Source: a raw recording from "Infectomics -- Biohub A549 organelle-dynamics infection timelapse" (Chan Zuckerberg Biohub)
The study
Live human A549 lung adenocarcinoma cells carrying a fluorescent organelle reporter are filmed in 3D over time on Mantis, a combined label-free and light-sheet microscope, either uninfected or infected with Zika or dengue virus. The listed movies with this marker are uninfected controls and dengue infections (MOI 5).

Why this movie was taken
It is one of 12 uninfected control fields (wells B1 and B4), to compare with infected wells; this one is well B1, with no virus or vehicle added. Top panel: SEC61B fluorescence (green, endoplasmic reticulum). A viral sensor (magenta) is listed, but this well shows only background there, so its cells appear to lack it. Bottom panel: label-free phase of the same field, one plane. There are 50 frames, 26.6 min apart, from 3.5 to 25.24 h after the plate's other wells were infected (taking the archive's start time as the first frame). Scale 0.182 µm per pixel. Fluorescence is a projection that may not span the cells' whole depth, reduced in size, shown at gamma 0.7 with fixed contrast; the brightest parts can saturate. Bleaching, drift and focus are uncorrected. Fields of one well may overlap. The field was not chosen for what it shows and may be uneventful.

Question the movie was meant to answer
How do the endoplasmic reticulum signal, cell shape and cell behaviour look over about 22 h without infection, and does anything change?

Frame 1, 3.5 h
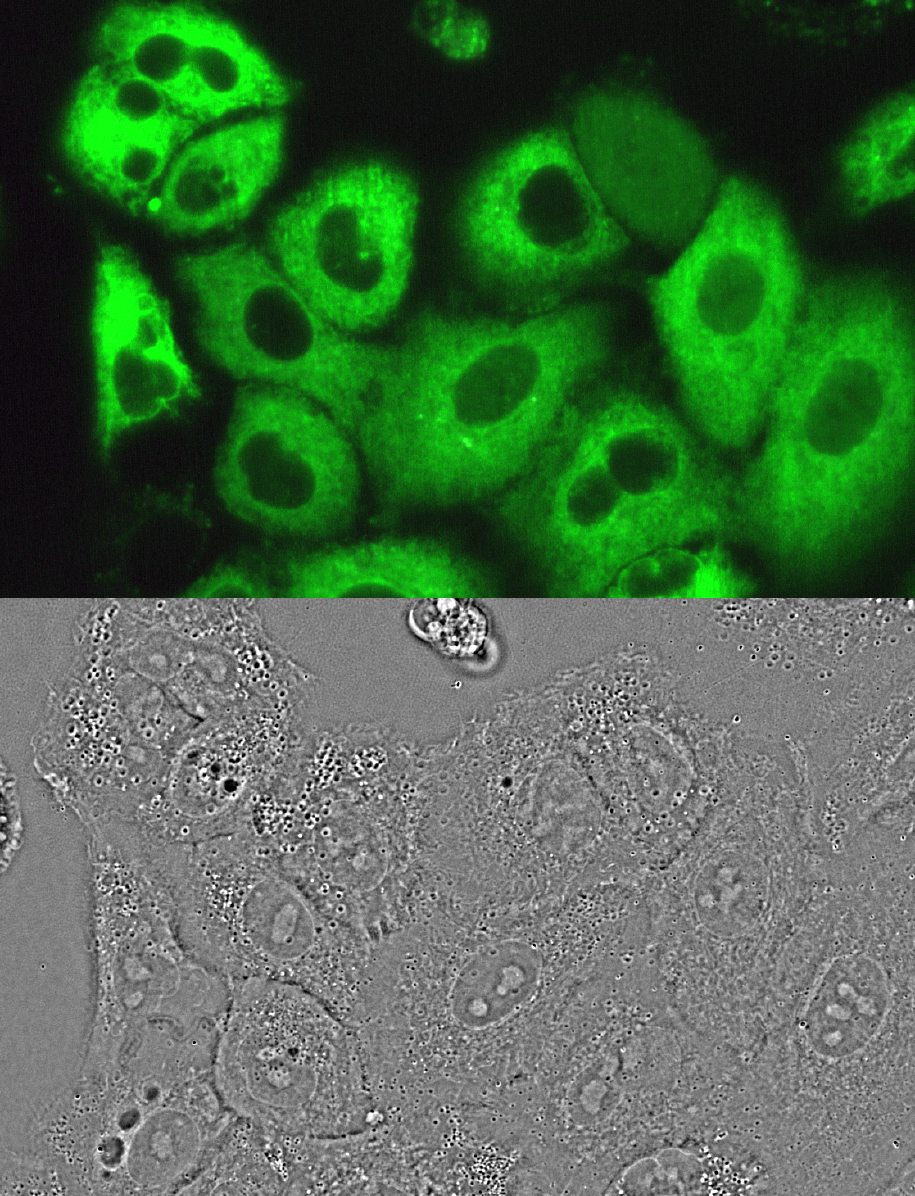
These A549 cells, an epithelial line from a human lung adenocarcinoma, carry a reporter on SEC61B, a tail-anchored subunit of the translocon through which new secretory and membrane proteins enter the endoplasmic reticulum. The ER is continuous with the outer nuclear membrane, so the reporter fills the cytoplasm and outlines nuclei as dark ovals. Dengue and Zika are known to reshape this membrane into replication sites; this uninfected well shows how much the ER and the cells change on their own.

At the start the cells are mostly spread and attached, forming a patchy sheet with a free edge. They are in interphase, with intact nuclear outlines and prominent nucleoli in phase, consistent with active ribosome production. ER signal is densest around many nuclei and thins outward, while small granules, probably lipid droplets or endolysosomes, crowd the cytoplasm. Reporter level varies widely: some cells at the free edge are very bright, and one near its lower part is almost unlabelled despite a clear nucleus and large vacuoles. One dim cell glows evenly even over its nucleus, suggesting that its reporter is partly soluble or mislocalised. Some cells hold paired nuclei, probably from failed cytokinesis. A rounded, refractile body at the free edge is probably a dying or detached cell.

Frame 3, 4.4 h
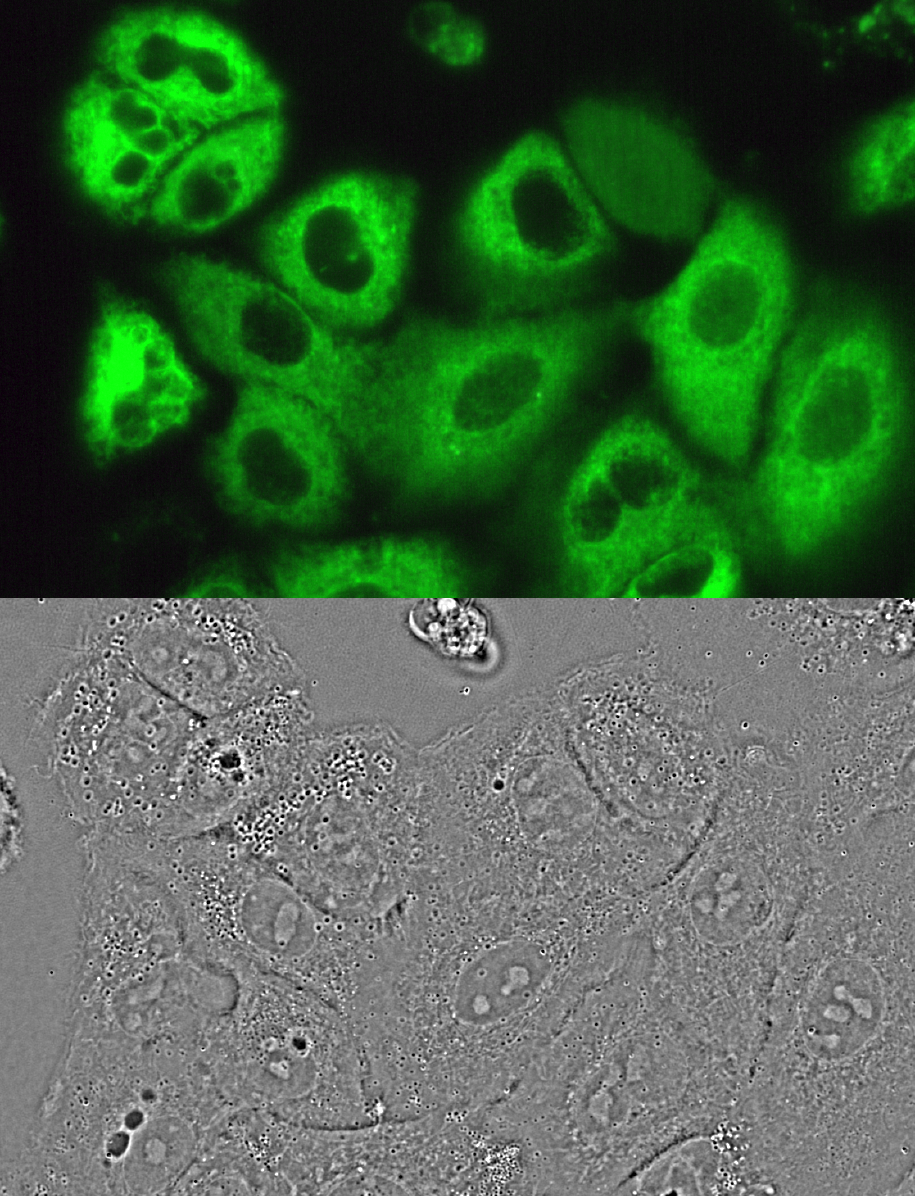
The sheet stays in interphase and keeps its neighbours, while the clearest remodelling is inside the brightest, most reporter-rich cells. In the very bright cell at the free edge, the dense ER mass loses its straight outer margin and becomes more compact. Its inner side now surrounds several rounded, reporter-free compartments where fewer were clear before. A bright cell in the cluster above develops a similar pattern by 3.9 h. These could be swollen vacuoles pushing the ER aside, or lobes of an irregular nucleus turning into view; phase does not settle it. High SEC61B expression can distort ER in other cells, so overexpression is a possible cause, and infection is not needed to explain it.

The topmost cell's two nuclear outlines now join as a dumbbell, so it may hold one lobed nucleus rather than the paired nuclei I suggested. Elsewhere ER looks slightly dimmer and softer, probably from focus or bleaching. The refractile body stays put, and no cell visibly enters mitosis.

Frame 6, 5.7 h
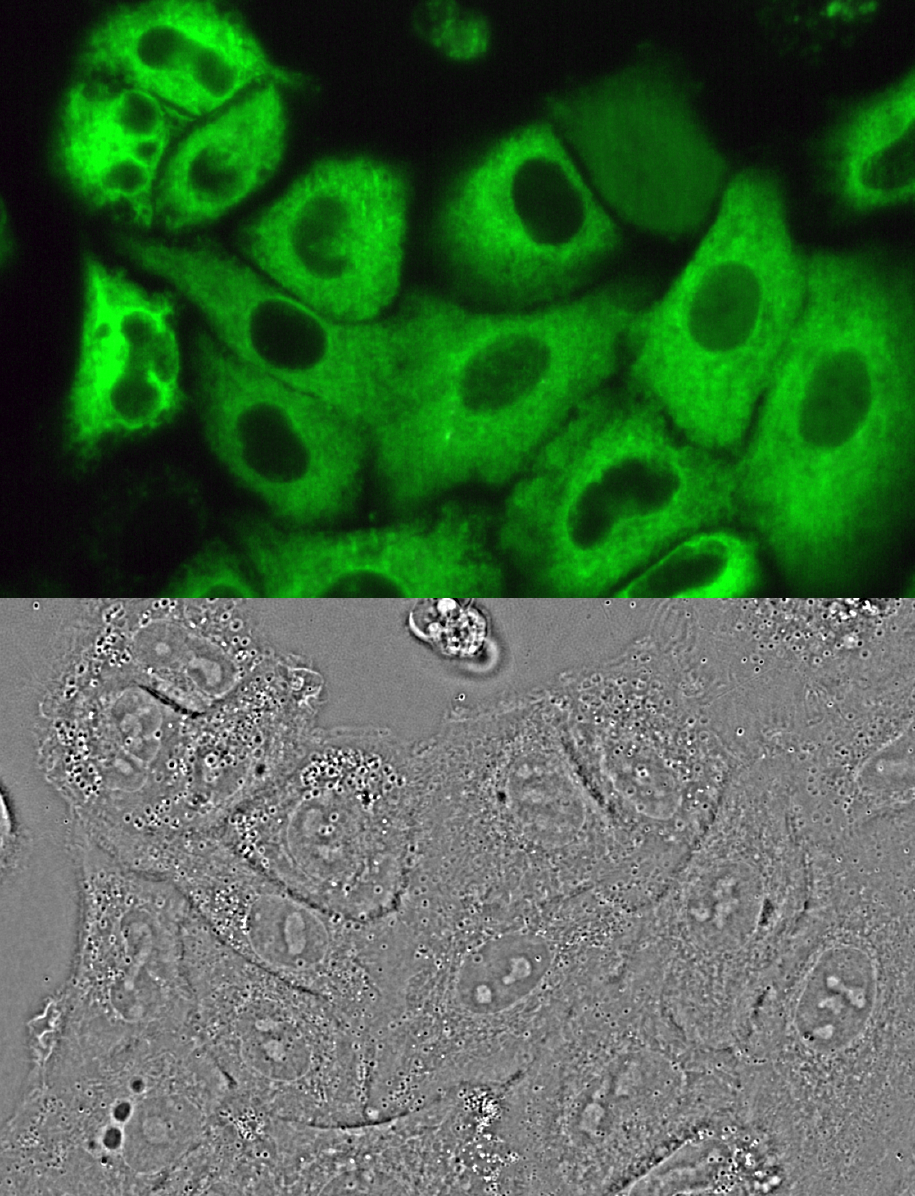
The bright edge cell's reporter-free compartments probably belong largely to one deeply lobed nucleus rather than to swollen vacuoles, which I had left open. By 5.7 h several have joined into a single scalloped outline wrapped in ER, and phase shows an elongated, folded nucleus with nucleoli there. A cell lower in the sheet alternates between one and two nuclear outlines, best explained by lobes passing through focus. ER also stays tucked into a nuclear notch in the cell below the upper cluster.

The sheet stays motile. The spindle-shaped cell between that cluster and the bright edge cell steadily stretches a tapered arm toward the free edge, while brief ruffles appear along the margin. Large clear vacuoles beside two nuclei vanish, but three in the nearly unlabelled cell persist. These may be macropinosomes, a route of uptake that KRAS-mutant cells can stimulate [PMC10720203], though the lost ones may simply have left the phase plane.

ER signal rises and falls between frames and recovers only in part, while the brightest cells keep dimming; focus probably explains the swings, and bleaching may explain the rest. No cell visibly divides.

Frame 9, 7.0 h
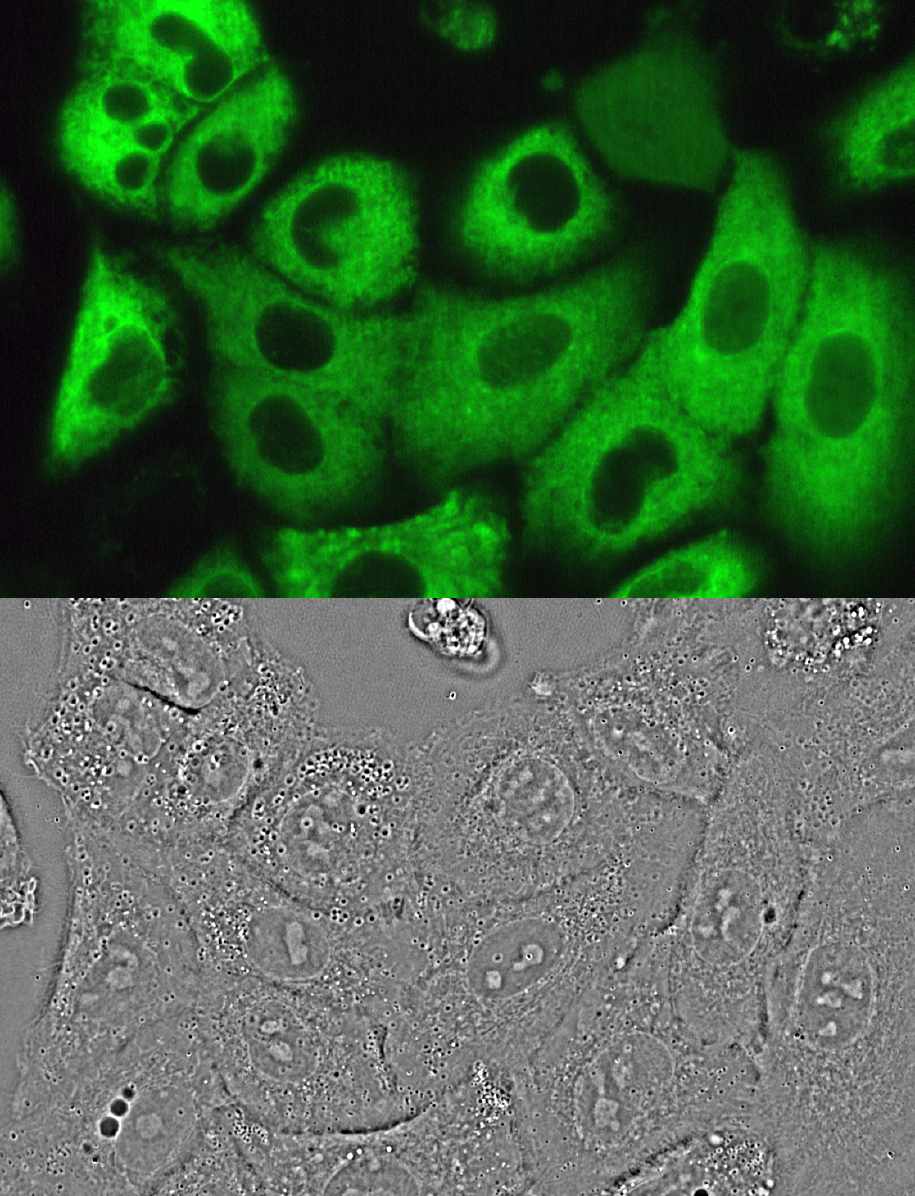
A cell cut by the upper edge, nearly unlabelled and full of granules, probably divides in this interval. At 6.2 h it is a sphere whose visible margin is fringed by long retraction fibres, the adhesive threads a mitotic cell leaves as it rounds. By 6.6 h a smaller, compact, granule-rich cell is flattening there, and by 7.0 h its faint reporter outlines an oval nuclear area. Its furrow and sister lie outside the view, so the division is inferred; the respreading argues against death.

The cell at the lower edge remodels its ER without rounding: the reporter gathers into coarse bright patches at 6.6–7.0 h around an intact nuclear outline. Margin thickening, ER sheets bunching together, or focus could contribute.

The bright edge cell respreads and its ER loosens into a broad wedge, so its earlier compaction was reversible. Its scalloped nuclear outline passes through two lobes at 6.2–6.6 h and becomes one smoother oval by 7.0 h. Flattening may be unfolding the nucleus, although rotation could also hide its lobes.

The spindle-shaped cell withdraws ER from its tapered arm. The dark space beside the central cell is not a tear: phase shows continuous, thin cytoplasm, so ER has probably drawn inward as lamellae shift. The cell above likewise gathers ER around a rounder nucleus. The three vacuoles persist, making newly formed macropinosomes less likely.

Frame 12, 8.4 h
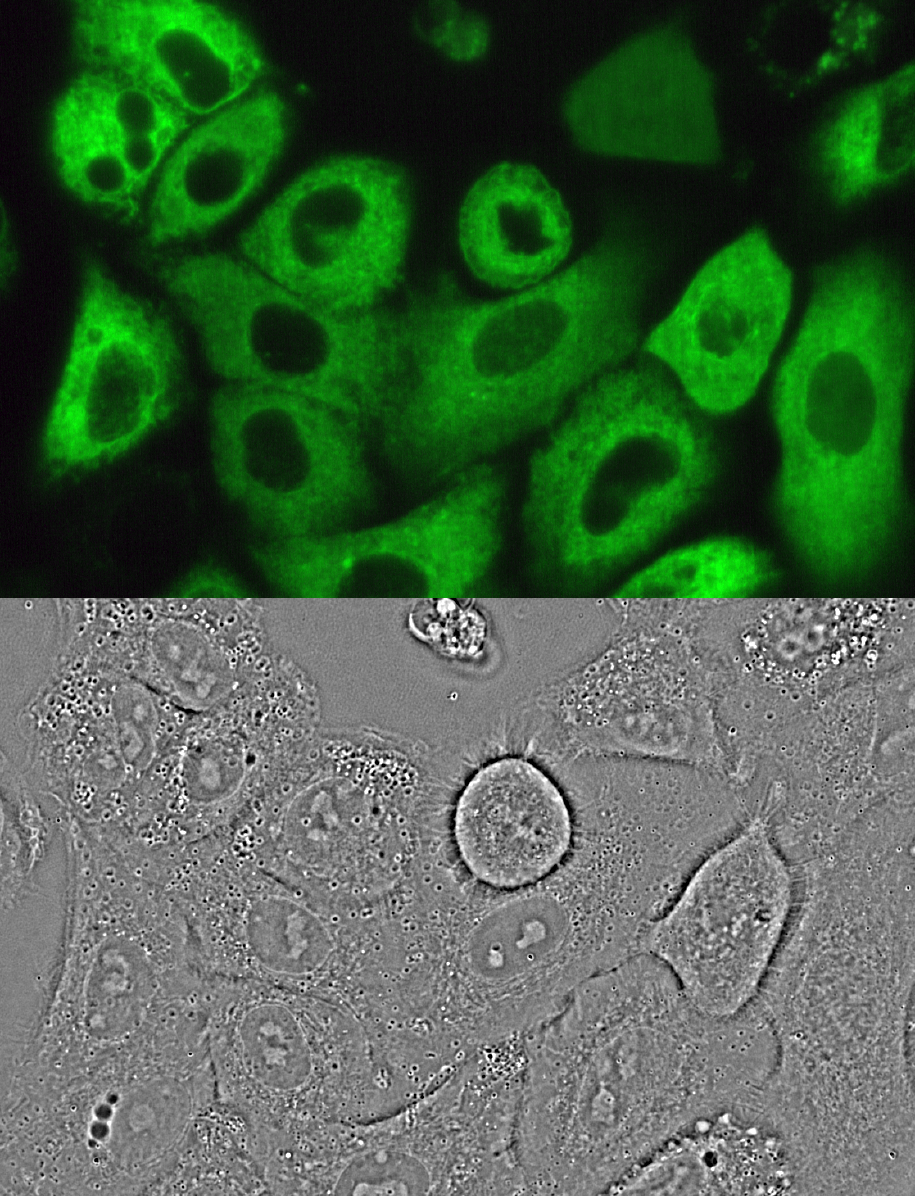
Two nearby cells enter mitosis, the first entries wholly within view. The cell above the central one rounds progressively and by 8.4 h is a refractile sphere anchored by retraction fibres. Its distinct nucleoli have faded, and ER now rings a jagged clear zone, consistent with envelope breakdown and ER exclusion from the chromosome and spindle region. An ER tongue indented its nucleus at 7.5–7.9 h while nucleoli were still visible, possibly where dynein and a centrosome were pulling on the envelope. Its perinuclear ER gathering at 7.0 h was therefore probably early rounding, not just shifting lamellae.

A tapered cell across the dark space from the central one follows faster: still spread with a smooth nucleus at 7.9 h, by 8.4 h it has contracted, lost clear nucleoli, and let reporter signal into a blurred nuclear area, suggesting prometaphase. The large cell beside it stays spread with a smooth nuclear outline, but its nucleoli, clear at 7.9 h, have faded by 8.4 h, probably late prophase. No cell shows separating chromosomes or a furrow.

The granular cell at the upper edge keeps flattening and regains nucleoli, as expected of a daughter returning to interphase. The lower-edge cell's coarse ER patches smooth out by 8.4 h, so they were temporary. Most other cells remain in interphase, and the three vacuoles persist.

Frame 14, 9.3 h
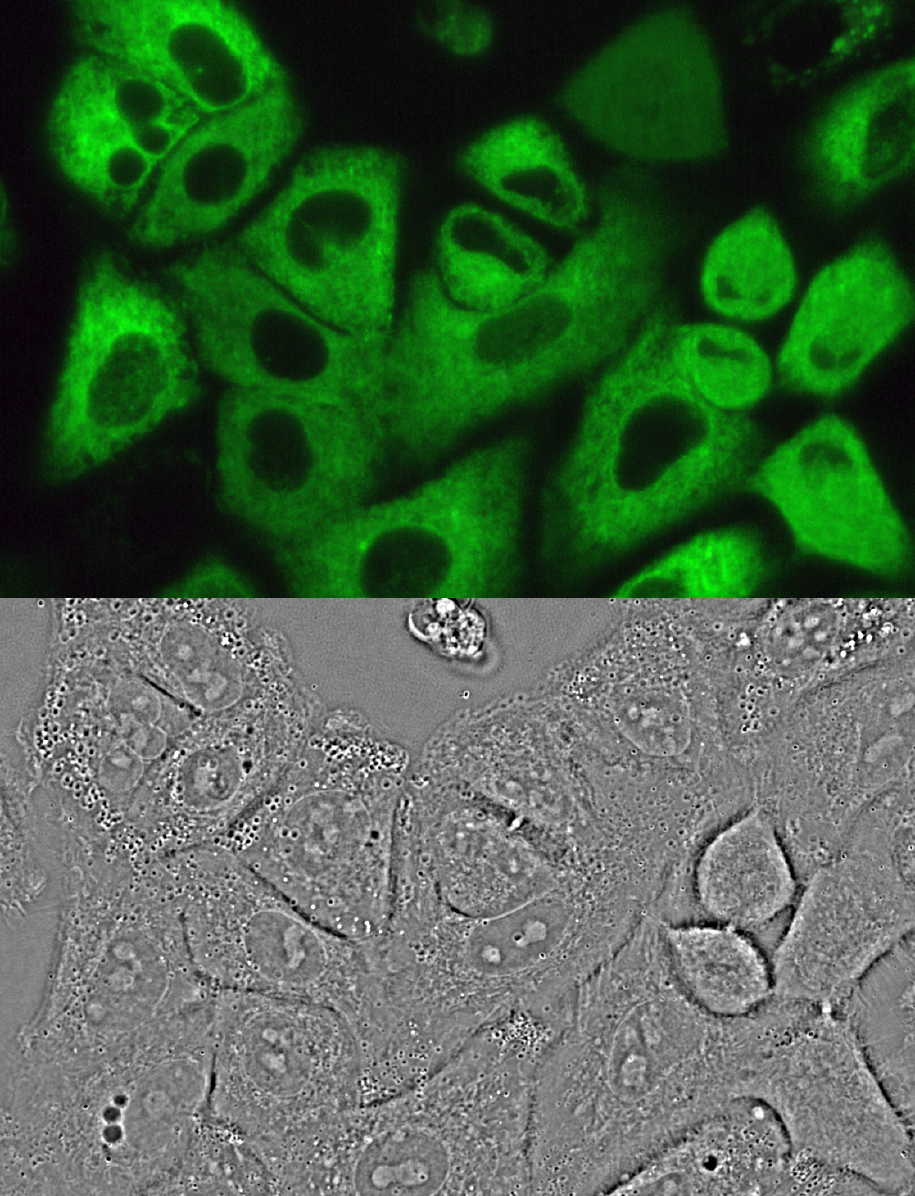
Three cells divide in this interval, and their daughters are at different stages of mitotic exit. The first sphere had split by 8.8 h into two flattening daughters with ragged, ER-free chromosome areas. By 9.3 h ER encloses these as larger, folded outlines and nucleolus-like bodies return in phase, consistent with chromatin decondensing and transcription resuming.

The second cell was still a sphere with a central clear zone at 8.8 h; its daughters are now separate but still rounded, with small, curved ER-free areas that probably hold compact chromosomes.

The large cell beside it, which had probably reached late prophase at 8.4 h, was rounded and waisted by 8.8 h with two separated chromosome-like masses in phase, probably in late anaphase, and its daughters are already respreading. A small body where they meet may be their midbody.

Sister cells show similar reporter brightness, so ER was shared fairly evenly. Uninfected mitosis alone can therefore remodel ER drastically within half an hour.

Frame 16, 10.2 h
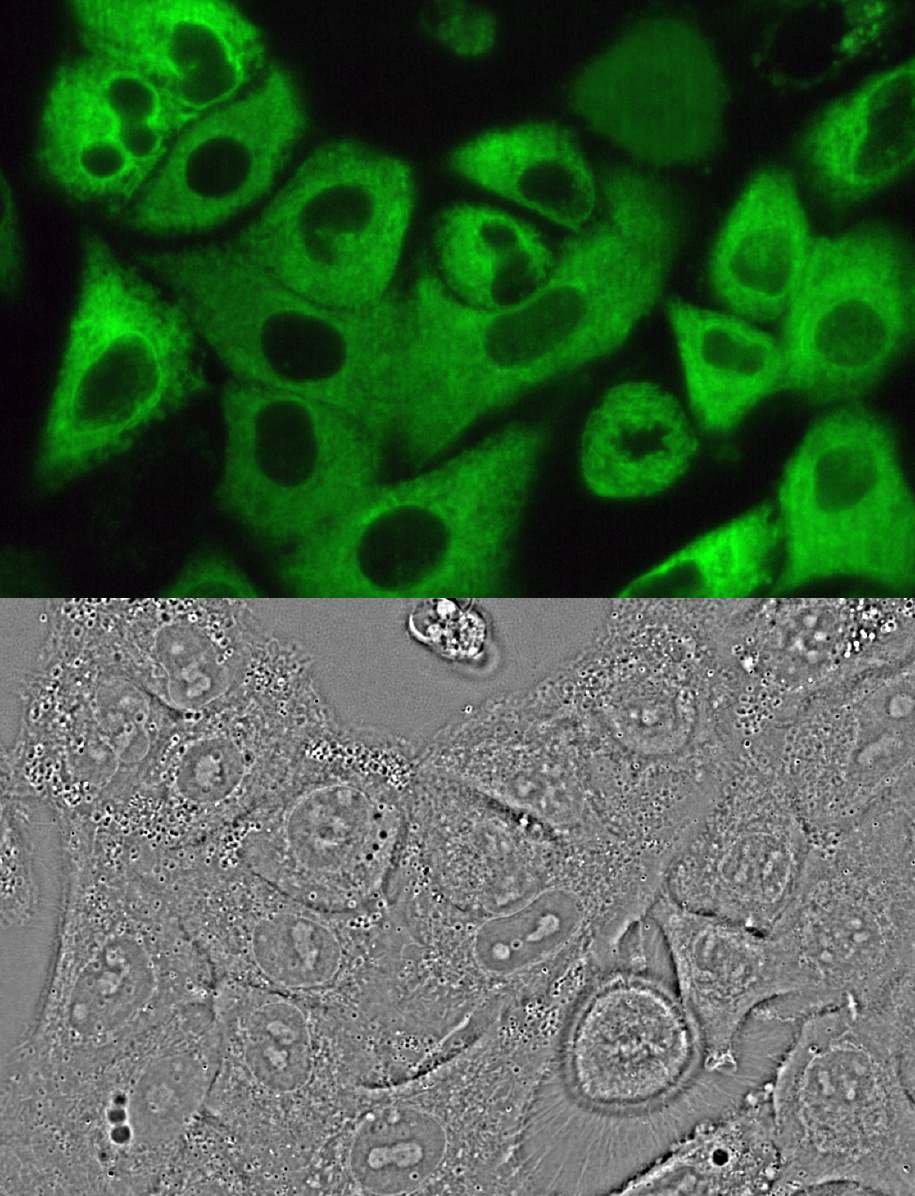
A fourth cell enters mitosis, the large neighbour touching the newly divided cells, while the earlier daughters rebuild interphase nuclei. At 9.7 h this cell is still spread, with a sharp, ER-free nuclear area, and its nucleoli are harder to make out, probably late prophase. By 10.2 h it is a sphere with a broad fan of retraction fibres over the ground it vacated. Its ER has condensed into a coarse shell around a jagged clearing, and phase shows granular material in the middle, probably chromosomes in prometaphase or metaphase. Its rounding therefore took under half an hour, presumably through actomyosin tension and mitotic adhesion loss.

In the four youngest daughters, small curved ER-free patches swell into ovals by 10.2 h, nucleolus-like bodies return, and the cells respread, as expected when reformed envelopes import protein and chromatin decondenses. The first pair differs: its upper nucleus smooths to an oval, while ER still divides the lower one into lobes. Nuclear irregularity can thus persist over an hour after uninfected division.

